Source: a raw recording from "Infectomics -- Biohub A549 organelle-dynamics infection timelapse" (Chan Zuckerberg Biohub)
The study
Live A549 human lung adenocarcinoma cells carrying a fluorescent organelle reporter are filmed in 3D over time on Mantis, a combined label-free and light-sheet microscope. The archive covers uninfected, Zika virus and dengue virus conditions; for this marker, the listed movies are uninfected controls and dengue.

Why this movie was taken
It is one of 12 dengue fields (MOI 5, wells B2 and C4), collected alongside 12 uninfected fields to follow organelles during infection. It was not chosen for what it shows and may be uneventful. Top: TOMM20 (mitochondria, green), light-sheet fluorescence, the archive's projection, which may not span the whole cell depth; gamma 0.7, brightest parts can saturate. Bottom: label-free phase of the same field, one plane. The archive lists a viral sensor (magenta), but this well shows only background there, so no channel reports which cells are infected. 33 frames, 28.3 min apart, from 3.5 h to 18.58 h after infection (taking the archive's 'hours post perturbation' as the first frame); 0.178 µm per pixel. Bleaching, drift and focus are uncorrected. Fields of one well can overlap, so they are not independent replicates.

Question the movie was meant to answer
Do the mitochondrial signal and the cells' appearance in phase change over these hours after dengue virus is added, and if so, how and when?

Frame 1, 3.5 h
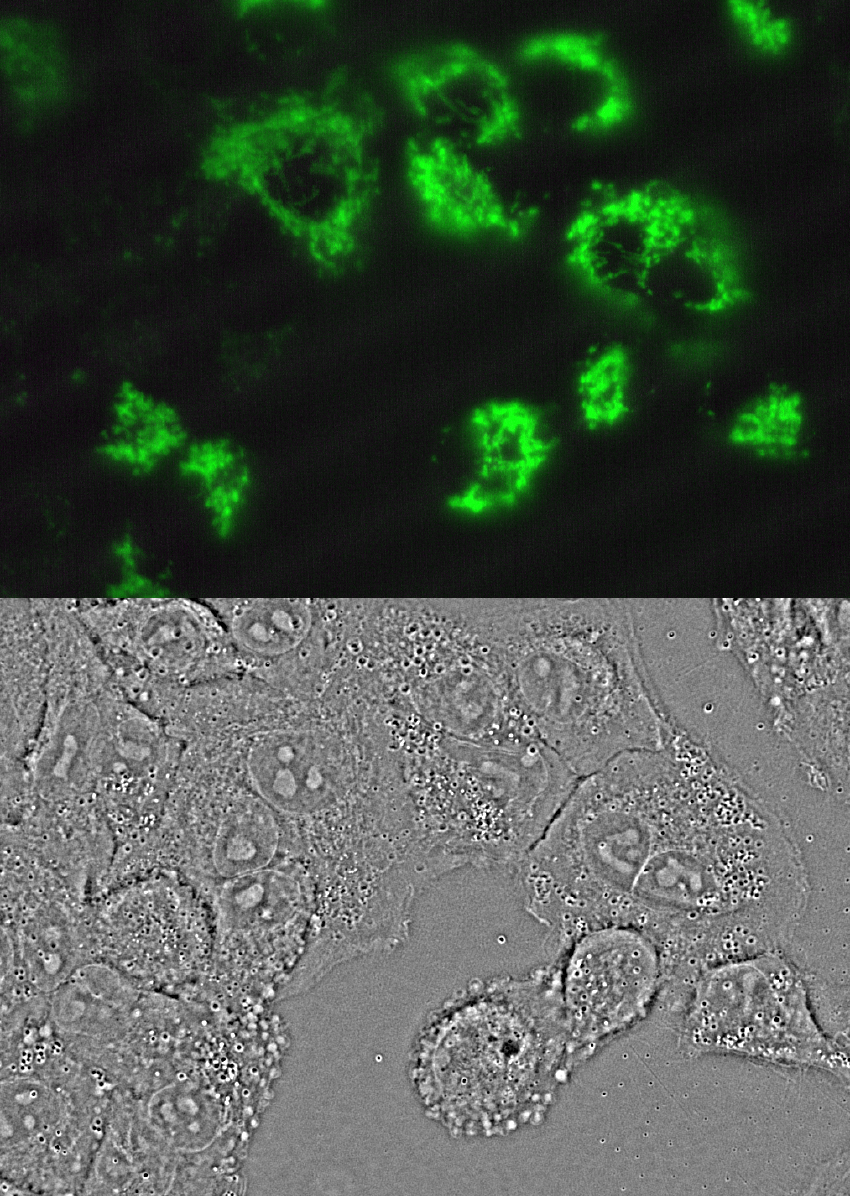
These A549 cells form an epithelial sheet with free edges, and each labelled cell carries its mitochondria as a network that fuses, divides and moves along microtubules. TOMM20, a receptor of the outer-membrane import machinery, marks that network. Dengue enters by endocytosis and replicates on remodelled ER membranes, which touch mitochondria. In other work, its proteins have been reported both to elongate mitochondria (NS4B) and to cleave mitofusins (NS2B3), so the direction of any change is open. At 3.5 h, infected cells would probably still be in entry and early translation, and nothing here shows which cells those are.

Most labelled cells look healthy. Their mitochondria gather around the nucleus, leaving the thin outer cytoplasm almost empty. In a cell with two closely apposed nuclei, probably binucleate, mitochondria ring both, and fine tubules cross one of them, so the network is at least partly filamentous. Many cells in the sheet show little TOMM20 despite intact nuclei and nucleoli, most likely because reporter expression or sampled depth varies. Refractile granules, probably lipid droplets or lamellar-type vesicles, crowd several cells. One cell at the gap is rounded, with a beaded surface and compact mitochondria: it may be poorly spread, near division or stressed. This early, virus need not be the cause.

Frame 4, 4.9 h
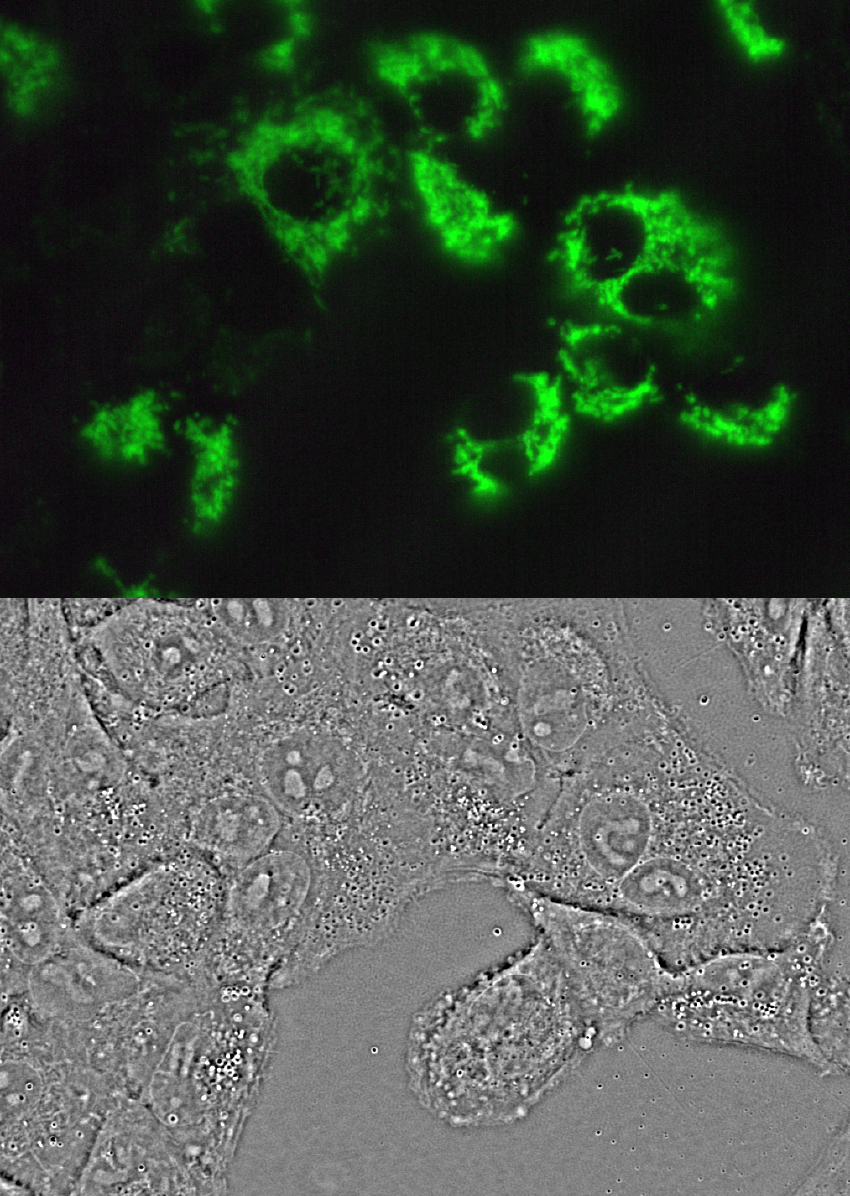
The cells at the gap are spreading and tightening their contacts, and their mitochondria redistribute as the cytoplasm flattens. The small oval cell beside the beaded one changes most: by 4.9 h it is angular and stretched between its neighbours, and its compact TOMM20 clump has opened into an arc around the nucleus, mostly after 4.4 h. The beaded cell becomes a smoother oval with fewer surface beads, while its mitochondria split into two groups around clear regions. This makes imminent division or progressive stress less likely than respreading; the pair could be recent daughters, but no division was recorded.

In the binucleate cell the two nuclei shift apart slightly, and the long tubules over one nucleus give way to a few short pieces. Several cells' nuclear outlines clear at the same time, so a change in sampled depth could explain this as well as fission. Elsewhere the networks and nucleoli look intact, with no field-wide sign of a dengue effect.

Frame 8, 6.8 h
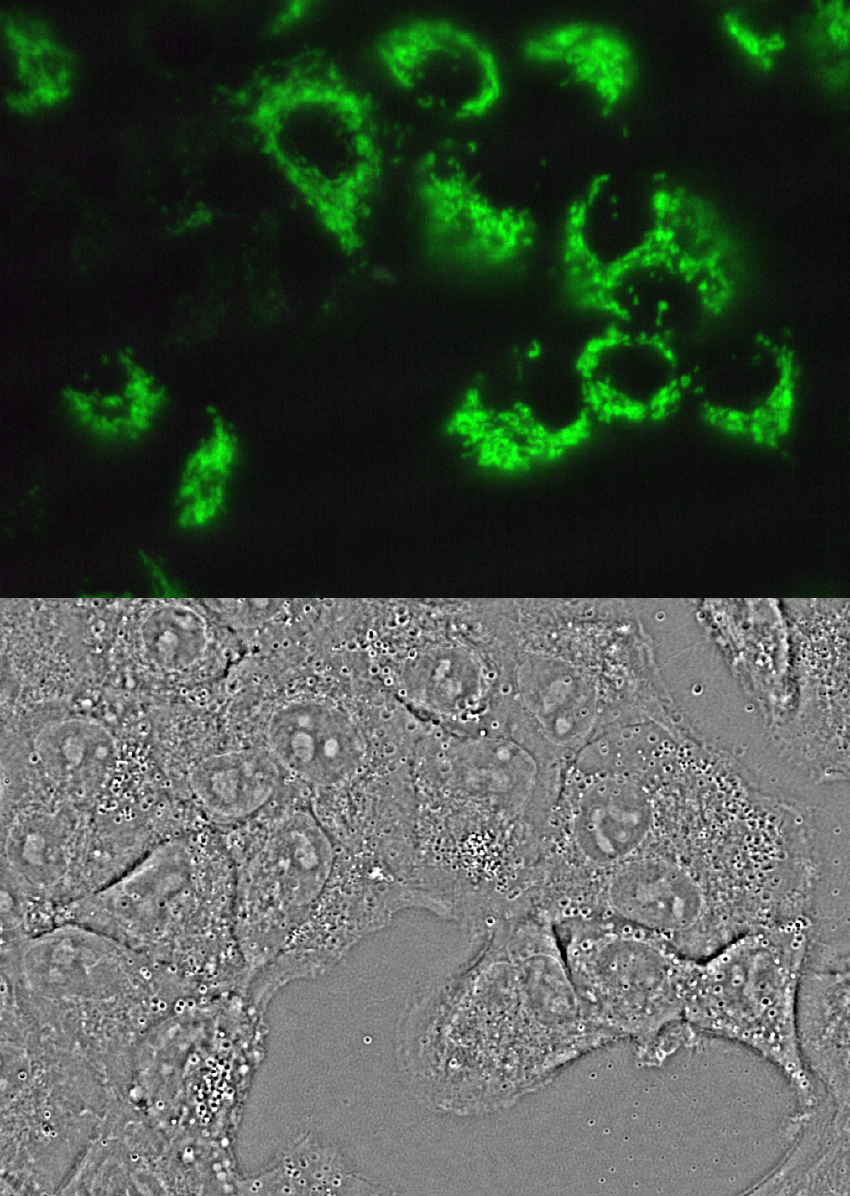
The once-beaded cell at the gap now completes its respreading and polarises. Its surface beads disappear and it pushes a broad, thin lamella into the open space, probably by actin polymerisation and new adhesions. Its mitochondria join into an arc by 5.4 h, then gather by 5.9 h between the nucleus and the advancing edge, where they stay. Microtubule transport probably repositions them as the cell flattens, leaving the lamella itself nearly empty. The neighbour's arc closes into a ring around its nucleus. Both changes fit recovery of shape and further weaken the stress reading.

In the binucleate cell, the mitochondrial ring opens on the far side of one nucleus while dots and short rods persist over the other. Fission is possible, but depth sampling varies: a nearby cell's network blurs by 6.8 h. Across the gap, a granule-rich edge cell becomes more raised and beaded, and its mitochondria compact slightly, suggesting local retraction. Nuclei and nucleoli remain intact, so no field-wide dengue effect is evident.

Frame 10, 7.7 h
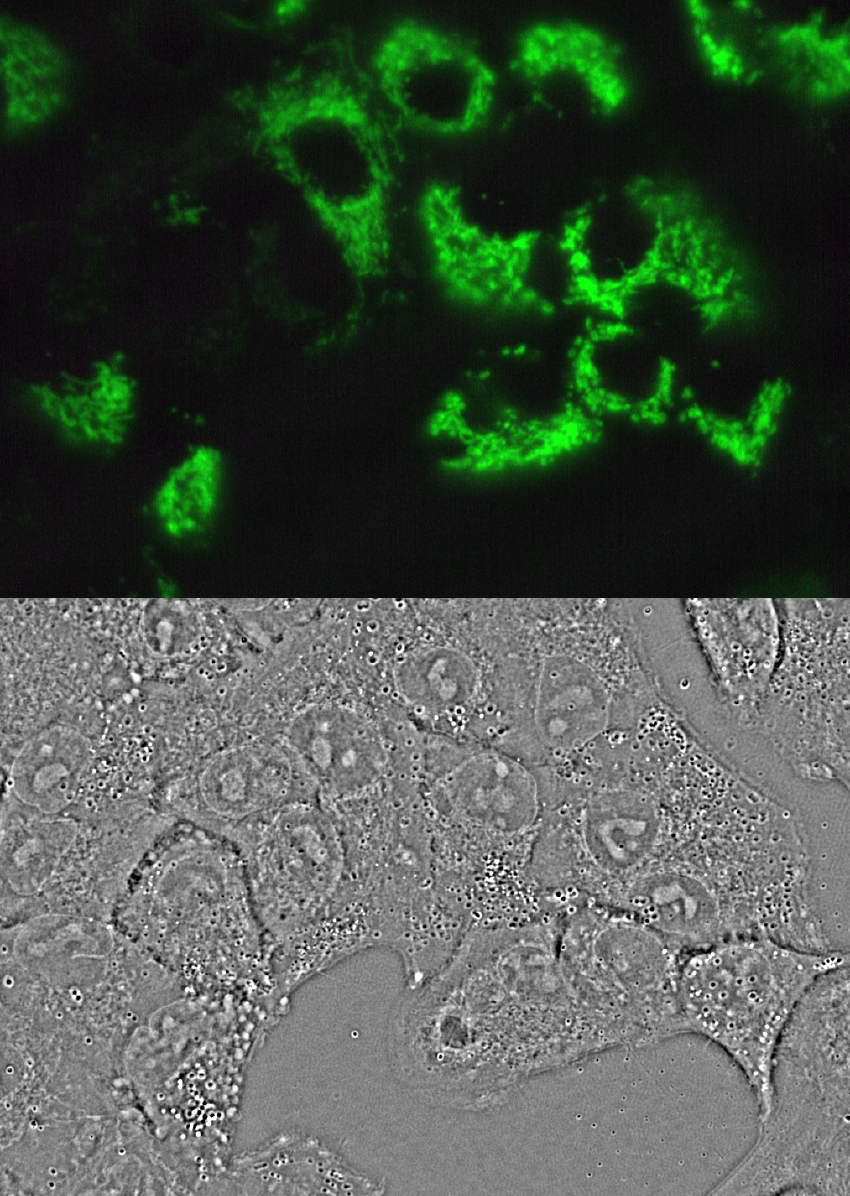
Contraction now competes with spreading in this sheet. The right-hand of the three small cells at the gap, already three-cornered at 6.8 h, retracts further by 7.7 h: its borders sharpen, its tail thins and its mitochondrial arc tightens into a V, probably as actomyosin pulls against remaining adhesions. A poorly labelled cell inside the sheet, left of the gap, has had a dark border since the start; at 7.3 h it shortens from a drawn-out wedge into a compact, beaded polygon. Its nucleus and nucleolus stay visible, so contraction is likelier than mitotic rounding. Meanwhile the sheet's upper edge advances into the gap.

The polarised cell keeps its lamella, but a dark, round body about 5 µm across appears near its front at 7.3 h, and mitochondria seem to skirt it by 7.7 h. Smaller dark inclusions came and went in this cell at 3.5–4.0 h and 5.4–6.3 h, so it is probably an enlarging vacuole rather than a single new macropinosome, although one phase plane could miss it between appearances.

In the binucleate cell, the pieces over the lower nucleus disappear as hazy mitochondria beside it sharpen; a neighbour's blurred network sharpens too, favouring changed depth over fission. Dispersed, local changes still show no field-wide dengue effect.

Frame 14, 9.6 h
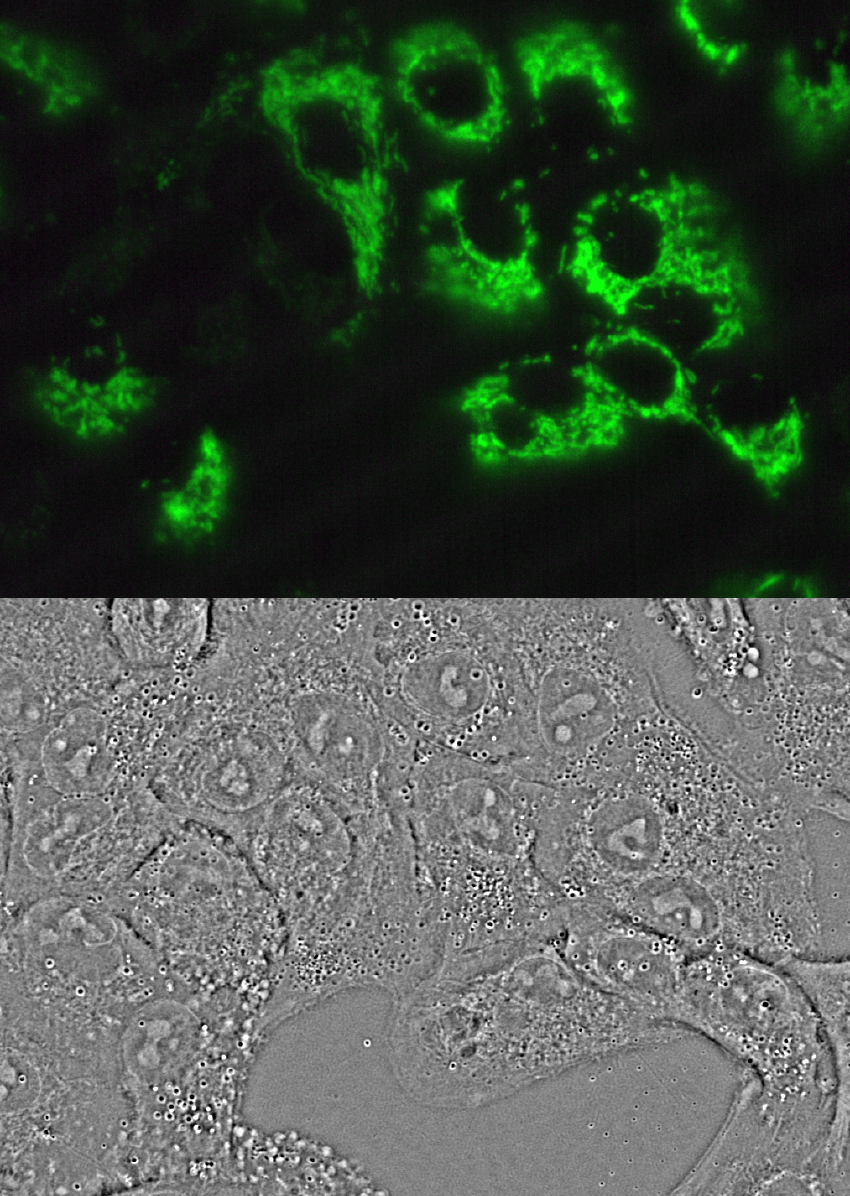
The right-hand cell at the gap reverses its retraction. It broadens from 8.2 h and by 9.6 h lies stretched along the edge, its V of mitochondria now a mass on one side of the nucleus. This looks like a normal adhesion and contractility cycle rather than lasting damage. The poorly labelled cell inside the sheet keeps a sharp border and a visible nucleus but loses many surface beads, as expected if its contraction is relaxing. Cells at the top and bottom margins draw up instead, so contraction remains local.

In the polarised cell, the dark body becomes irregular and mitochondria enclose its region by 9.6 h. A vacuole that excludes them, perhaps remodelling, still fits; lasting about two hours, it is less like a macropinosome, which usually shrinks sooner.

In the binucleate cell, rods reappear over the lower nucleus from 8.7 h and mitochondria surround the upper one. Neighbouring networks blur at 8.7 h and then sharpen, further favouring changing depth over fission. Filaments, nuclei and nucleoli persist, with no field-wide dengue effect.

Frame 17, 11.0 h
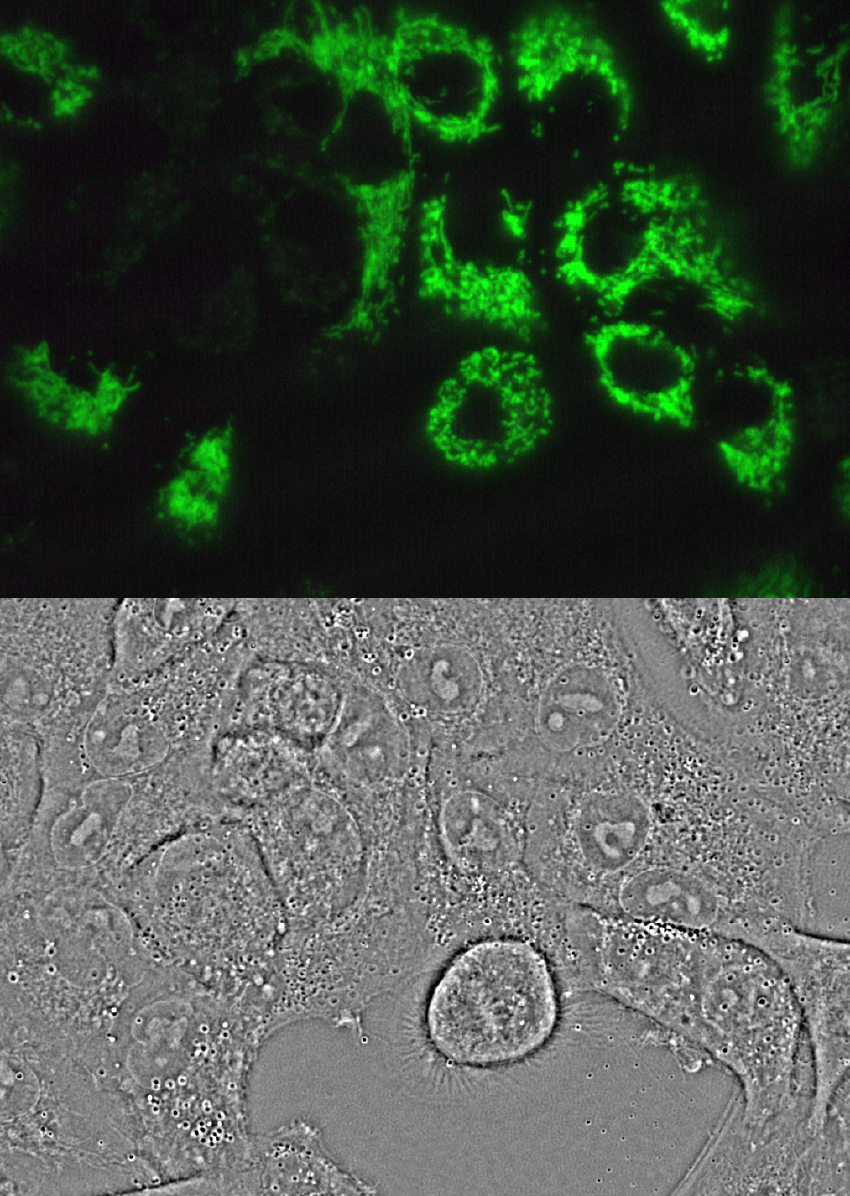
The polarised cell at the gap probably enters mitosis. It is still spread at 10.6 h; by 11.0 h it is a smooth sphere held by radiating retraction fibres. Cortical actomyosin tension and adhesion loss, with rising internal pressure, would drive such rounding. Its network is now short pieces around a clear centre, consistent with Drp1-driven mitotic fission and a spindle and chromosomes excluding mitochondria. Rounding alters the sampled slice, but detachment or stress seems less likely given the smooth outline. An A549 cycle takes roughly a day, so the recent-daughters idea from 4.9 h now looks unlikely.

Inside the sheet, a poorly labelled cell probably completes division faster. Its nucleus, clear at 9.6 h, is grainy and without distinct nucleoli at 10.1 h; by 10.6 h two strongly blebbing bodies already lie end to end, and by 11.0 h they are smoother. Blebbing is common as cells leave mitosis, though apoptosis remains possible until nuclei reform. The adjacent labelled cell's mitochondria now form two masses on either side of its clear nucleus, linked by thin strands; the dividing neighbour may press them away from the flank they share.

Other networks persist, so no shared dengue effect is evident, and which cells are infected is unknown.

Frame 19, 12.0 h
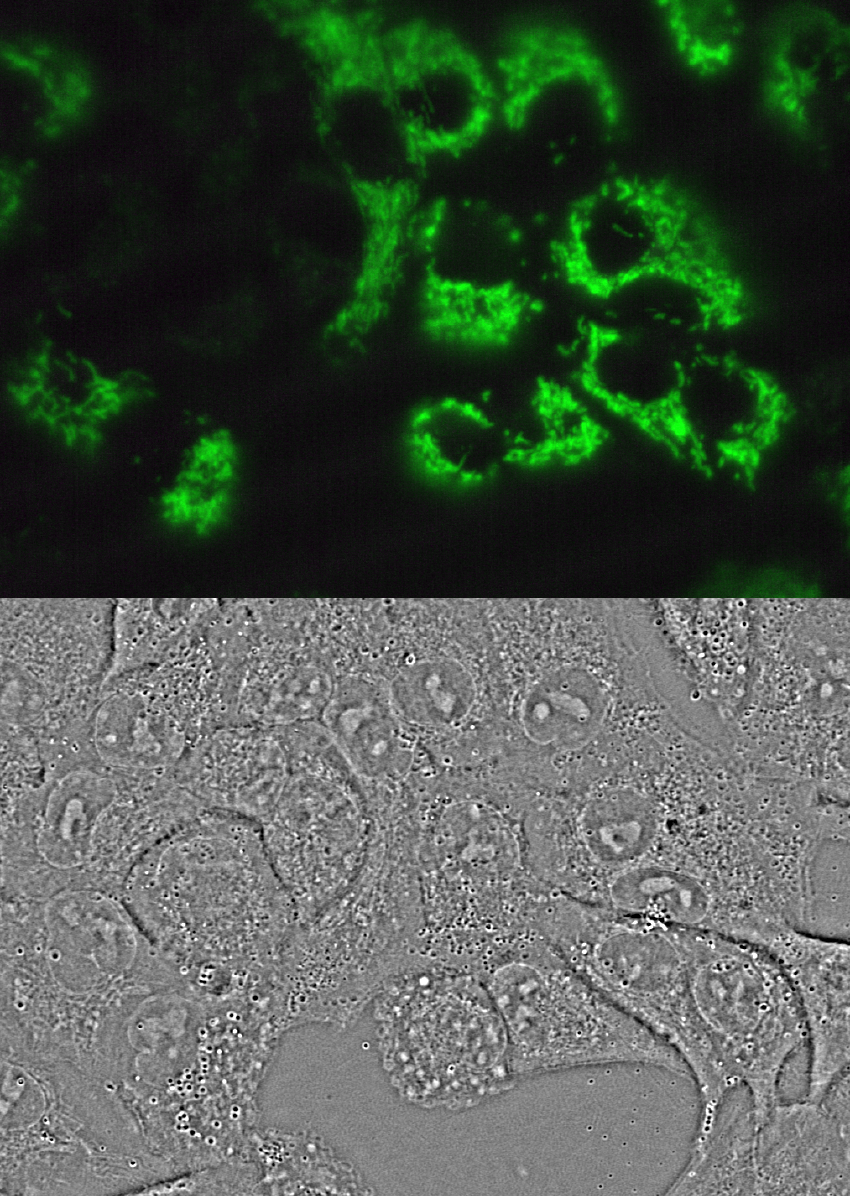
The rounded cell at the gap was in mitosis: by 11.5 h it has split into two touching daughters, each with a share of the TOMM20 network. Mitochondria are not made anew, so each daughter must inherit them; in other cells, fission and dispersal through the cytoplasm help divide them. The daughters then leave mitosis at different paces. The one against the sheet flattens along the edge and shows a clear nucleus with nucleoli by 12.0 h, its mitochondria gathered beside it; the gap-facing sister stays raised and beaded, probably because it has fewer contacts to spread on. Its network joins into an arc with a fine tubule, suggesting refusion, although blur limits this.

Inside the sheet, the paired bodies flatten without fragmenting, and the upper regains a nucleus with nucleoli, which favours division over apoptosis.

At least these cells still complete division after virus addition, but their infection status is unknown. Elsewhere networks persist, with some haze from depth.

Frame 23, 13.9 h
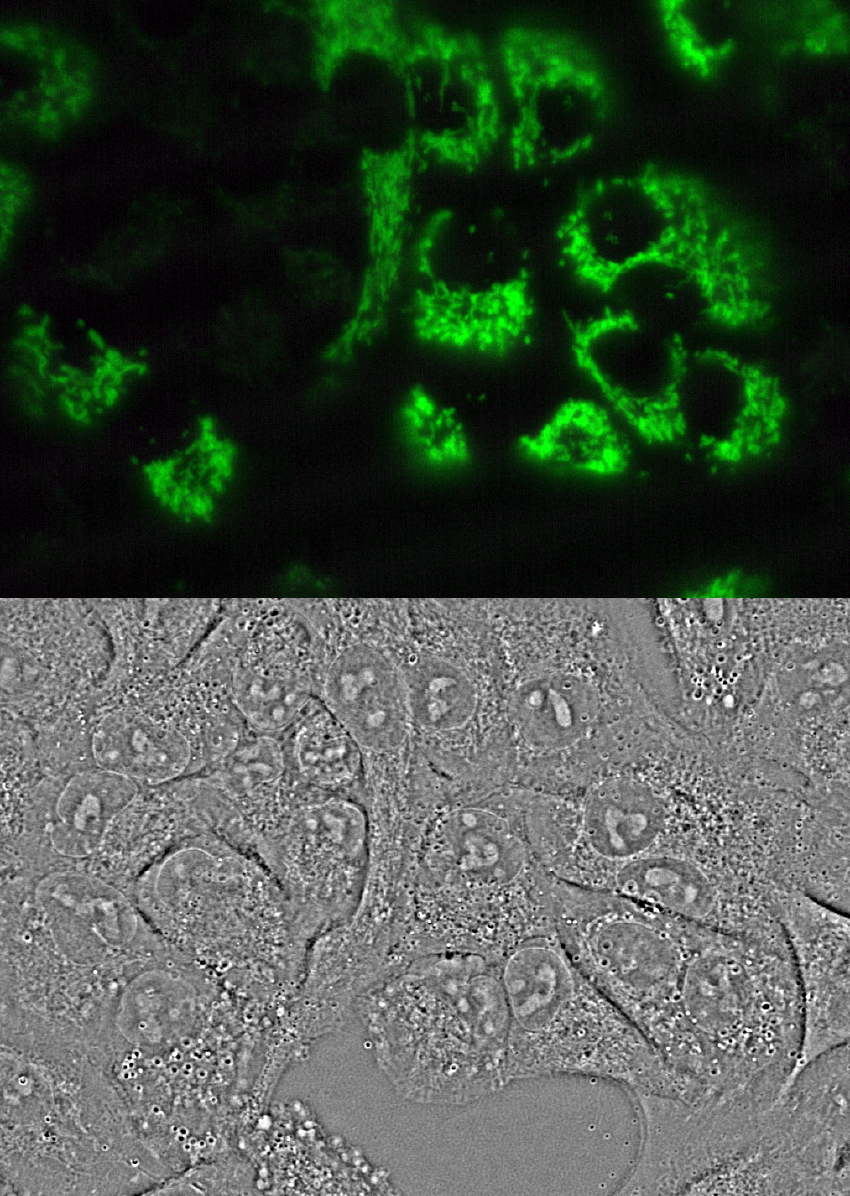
The two daughters at the gap are re-establishing themselves as interphase epithelial cells, in near mirror image. Their nuclei sit close to the shared border and their mitochondria gather on the outer sides. The slower, gap-facing daughter flattens, loses many beads and extends a thin margin; its arc has already been reduced to an outer patch by 12.5 h. Its sister's mitochondria surround a small clear region outside the nucleus by 13.4 h, possibly the centrosome and Golgi, or a vacuole.

Inside the sheet, another poorly labelled cell divides. Its single nucleus had lost its nucleoli by 12.0 h; at 12.5 h its borders darken around a grainy, streaked centre, at 12.9 h two sharply bounded bodies replace it, and by 13.9 h each has a nucleus with nucleoli. The daughters of the 10.6 h division can still be counted beside them, so this is a second division rather than that pair contracting. The adjacent labelled cell's two mitochondrial masses still flank its nucleus.

A granule-rich cell at the gap retracts and beads, while the opposite edge spreads inward. Other networks persist, without a shared dengue effect.

